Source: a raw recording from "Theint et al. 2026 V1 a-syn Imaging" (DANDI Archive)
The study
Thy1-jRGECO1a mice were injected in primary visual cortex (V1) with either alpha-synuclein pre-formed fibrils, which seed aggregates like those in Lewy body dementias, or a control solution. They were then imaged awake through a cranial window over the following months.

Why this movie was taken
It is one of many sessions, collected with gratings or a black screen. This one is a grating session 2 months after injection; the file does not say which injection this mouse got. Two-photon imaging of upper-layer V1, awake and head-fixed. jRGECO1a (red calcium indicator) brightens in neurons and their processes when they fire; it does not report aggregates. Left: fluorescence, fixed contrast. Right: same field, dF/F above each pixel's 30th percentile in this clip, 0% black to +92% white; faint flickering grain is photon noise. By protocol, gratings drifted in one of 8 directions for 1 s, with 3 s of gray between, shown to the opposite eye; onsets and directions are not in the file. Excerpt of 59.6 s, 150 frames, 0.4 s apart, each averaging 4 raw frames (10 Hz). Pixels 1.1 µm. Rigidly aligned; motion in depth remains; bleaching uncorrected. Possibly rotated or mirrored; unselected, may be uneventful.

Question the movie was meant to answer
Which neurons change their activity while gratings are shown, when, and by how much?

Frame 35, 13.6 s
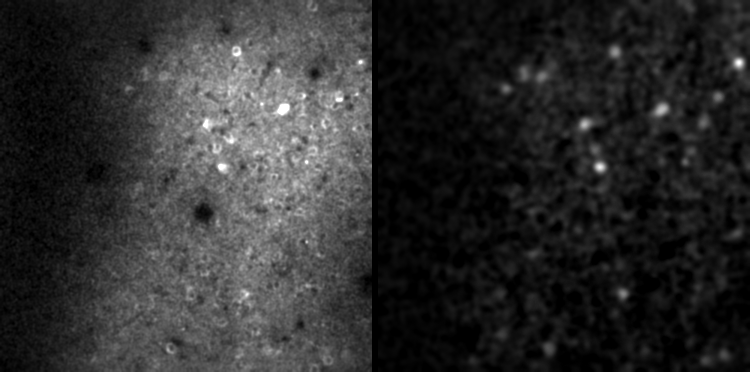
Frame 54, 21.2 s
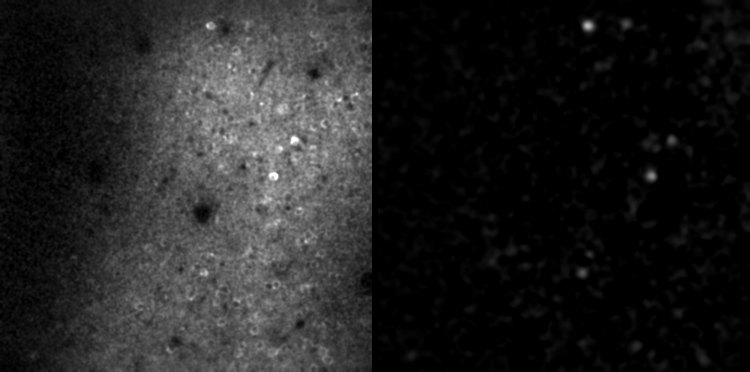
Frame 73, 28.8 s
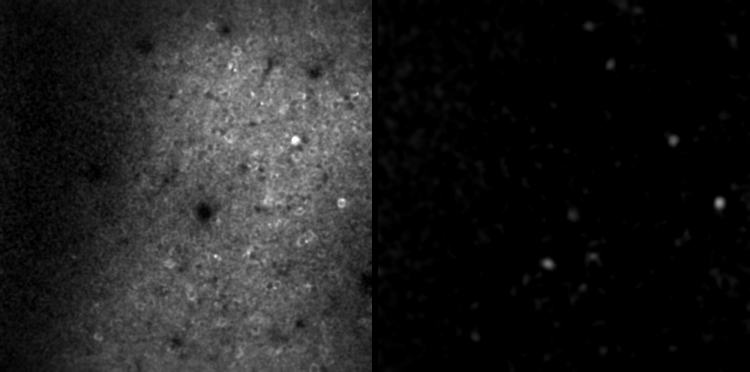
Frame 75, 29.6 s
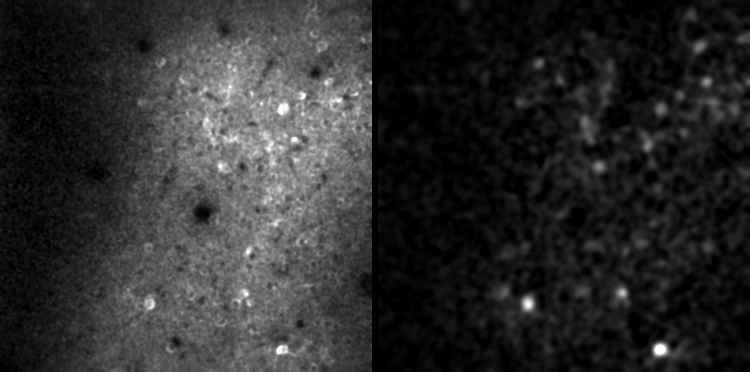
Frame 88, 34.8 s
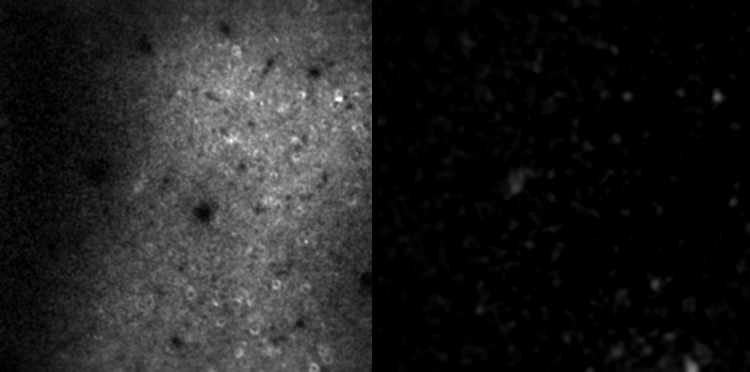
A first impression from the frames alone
Specific small ensembles return after about 32 s, as a fixed-order eight-direction sequence would predict. Two distinct groups reappear at the same positions about 32 s apart. At 8.4 s the two clearest somata are one near the upper edge and one near the lower edge, and the same two are among the brightest at 40.8 s. At 20.4-21.2 s two central neurons and an upper-edge neuron fire, and all three are elevated again at 52.4 s. Single cells may do the same: the neuron under the central pair at 13.6 and 45.6 s, and a lower neuron at 16.8 and 49.2 s. This gives a cellular basis to the earlier measured similarity peak at 32 s (mean correlation 0.12). Eight directions at 4 s each make 32 s, so a fixed order with direction-tuned cells is a natural inference. Counting against it, only one full repeat fits in the clip, several of these cells also fire at other times, and I picked the pairs by eye.

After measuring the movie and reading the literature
Visual neurons repeat a 32-second grating cycle
In one mouse's visual cortex the pattern of active neurons recurs every 32 seconds and keeps the same order a month apart, which is what ordinary direction-tuned cells would do if eight gratings were shown in one fixed, repeating order.

The question is whether neurons in this grating session reactivate in the same pattern every 32 s, as eight gratings in a fixed order would produce. They do, but the stimulus log is missing, 64 and 96 s could not be tested, and 3 of the 7 cells named by the first reader are poor examples.

Similarity at 32 s is concentrated in the first 1.2 s of each 4 s slot, where an evoked response should be. With each presentation reduced to one vector of cell responses, and the response common to all presentations removed, those eight apart correlate at 0.30. No other separation exceeds 0.03, and 13 of 14 presentations match best exactly eight away. A scan blind to response window gives p=0.0002. Removing image shift, sharpness and brightness leaves 14 of 14. The effect is carried by a minority: 20 of 151 cells are individually reliable, and without the best 20 only 6 of 14 match.

One lower-edge and one upper-edge neuron are nearly perfect, firing at three and four cycle positions and again 32 s later. Another upper-edge neuron, one central neuron and the cell under the central pair repeat poorly. What returns is a population pattern with overlapping members, not private ensembles.

The eight-trial recurrence is above chance in four of four other grating movies at a chosen phase, and in three of four under the blind scan. It is absent in the one black-screen movie.

The decisive test used the 1-month movie of the same field. Counting slots from recording start, 140 matched cells show the same position preferences a month apart (mean correlation 0.53), and the identity pairing is best of 40,320. Fifty-six of 140 share a preferred position, against 8 to 16 for rotated orders. The same cells at a black screen give zero. This rests on one mouse and two sessions. It also passes with the 40 best cells removed.

A fixed order, started with the recording and reused across sessions, explains all this. An intrinsic rhythm or chance does not. That the eight positions are the eight directions is inferred. Whether all mice saw the same order is unsettled.

The record is silent on order and the paper could not be opened. Stable responses to ordered gratings over weeks are established in mouse V1 (PMC8397766), so the biology is ordinary. What is left is a practical fact: relative stimulus identity in mouse 323 can be recovered without a log. It carries a caution, since direction and sequence position are confounded and predictability alters V1 gain (PMC9981605).

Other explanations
1. Randomised directions with look-alikes picked by eye: about 1%. Against: 13/14 best matches at 8 trials; identity pairing 1 of 40,320. For: 3 of 7 hand-picked cells do not hold up.
2. One long seeded pseudo-random list reused in each session: about 2%. Explains the match across months, not the recurrence at 8 trials alone within a clip.
3. Intrinsic 32 s rhythm, arousal or ensemble reactivation: about 1%. Against: absent in the black screen, confined to the evoked window, locked to recording start a month apart. Caveat: only one black-screen movie, from a different session month.
4. Motion, focus, light leak, averaging or display: <1%. Residual shift has no 32 s repeat and regression leaves the effect; dim edge shows none. Rigid alignment, 4-frame averaging, or the per-pixel percentile baseline (right panel; mine was likewise a constant per ROI) cannot create a lag of 80 movie frames specific to cell patterns. The excerpt does limit the result to 1.9 cycles.
5. Spliced or repeated frames: none found.
6. A common response to every grating: mean trial removed, lag 8 remains.

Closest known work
Nearest, opened: PMC8397766. Mouse V1, 12 grating directions 'presented in order', 8 repeats, same neurons followed for weeks; tuning stable (96% of tuned cells within one step). Same: ordered gratings, repeatable responses across weeks. Differs: GCaMP6s, known stimulus log, no synuclein. What is left as new is only a dataset fact: the order in this archive was fixed and repeating (one mouse, two sessions), inferred from activity alone.
PMC6181368 (opened): Thy1-jRGECO1a mice, 8 grating directions, tuned V1 cells; anaesthetised; order not the subject.
PMC9981605 (opened): predictable versus random grating sequences change V1 gain; a caveat for any fixed order.
PMC8643497 (opened): cortical dysfunction after fibril seeding; no grating result in the passages returned.
PMC8376248 (listing only): V1 ensembles lasting weeks. PMC11499870 (listing only): slow drift of orientation preference.

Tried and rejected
- Same order in different mice: not settled. Trial-similarity pattern against the mouse 323 template: p=0.14, 0.035, 0.59 for mice 969, 123, 284, uncorrected; evoked phase also differs between mice. Within mouse 323 the sessions match at zero shift (r 0.83, p=0.0001).
- Frame-level lag statistic: in this movie corrected p=0.065; the other grating movies 0.006, 0.40, 0.98, 0.95. Diluted by frames outside the evoked window; replaced by trial vectors and a blind scan.
- 12 s peak at frame level (uncorrected p=0.013) is about 0 at trial level.
- First ROI for the lower-edge cell was a neighbour firing once at 29.6 s; corrected in a check.
- A first motion-regression script failed on a library argument; rerun in a check.
- 64 and 96 s lags and the stimulus log: not available.

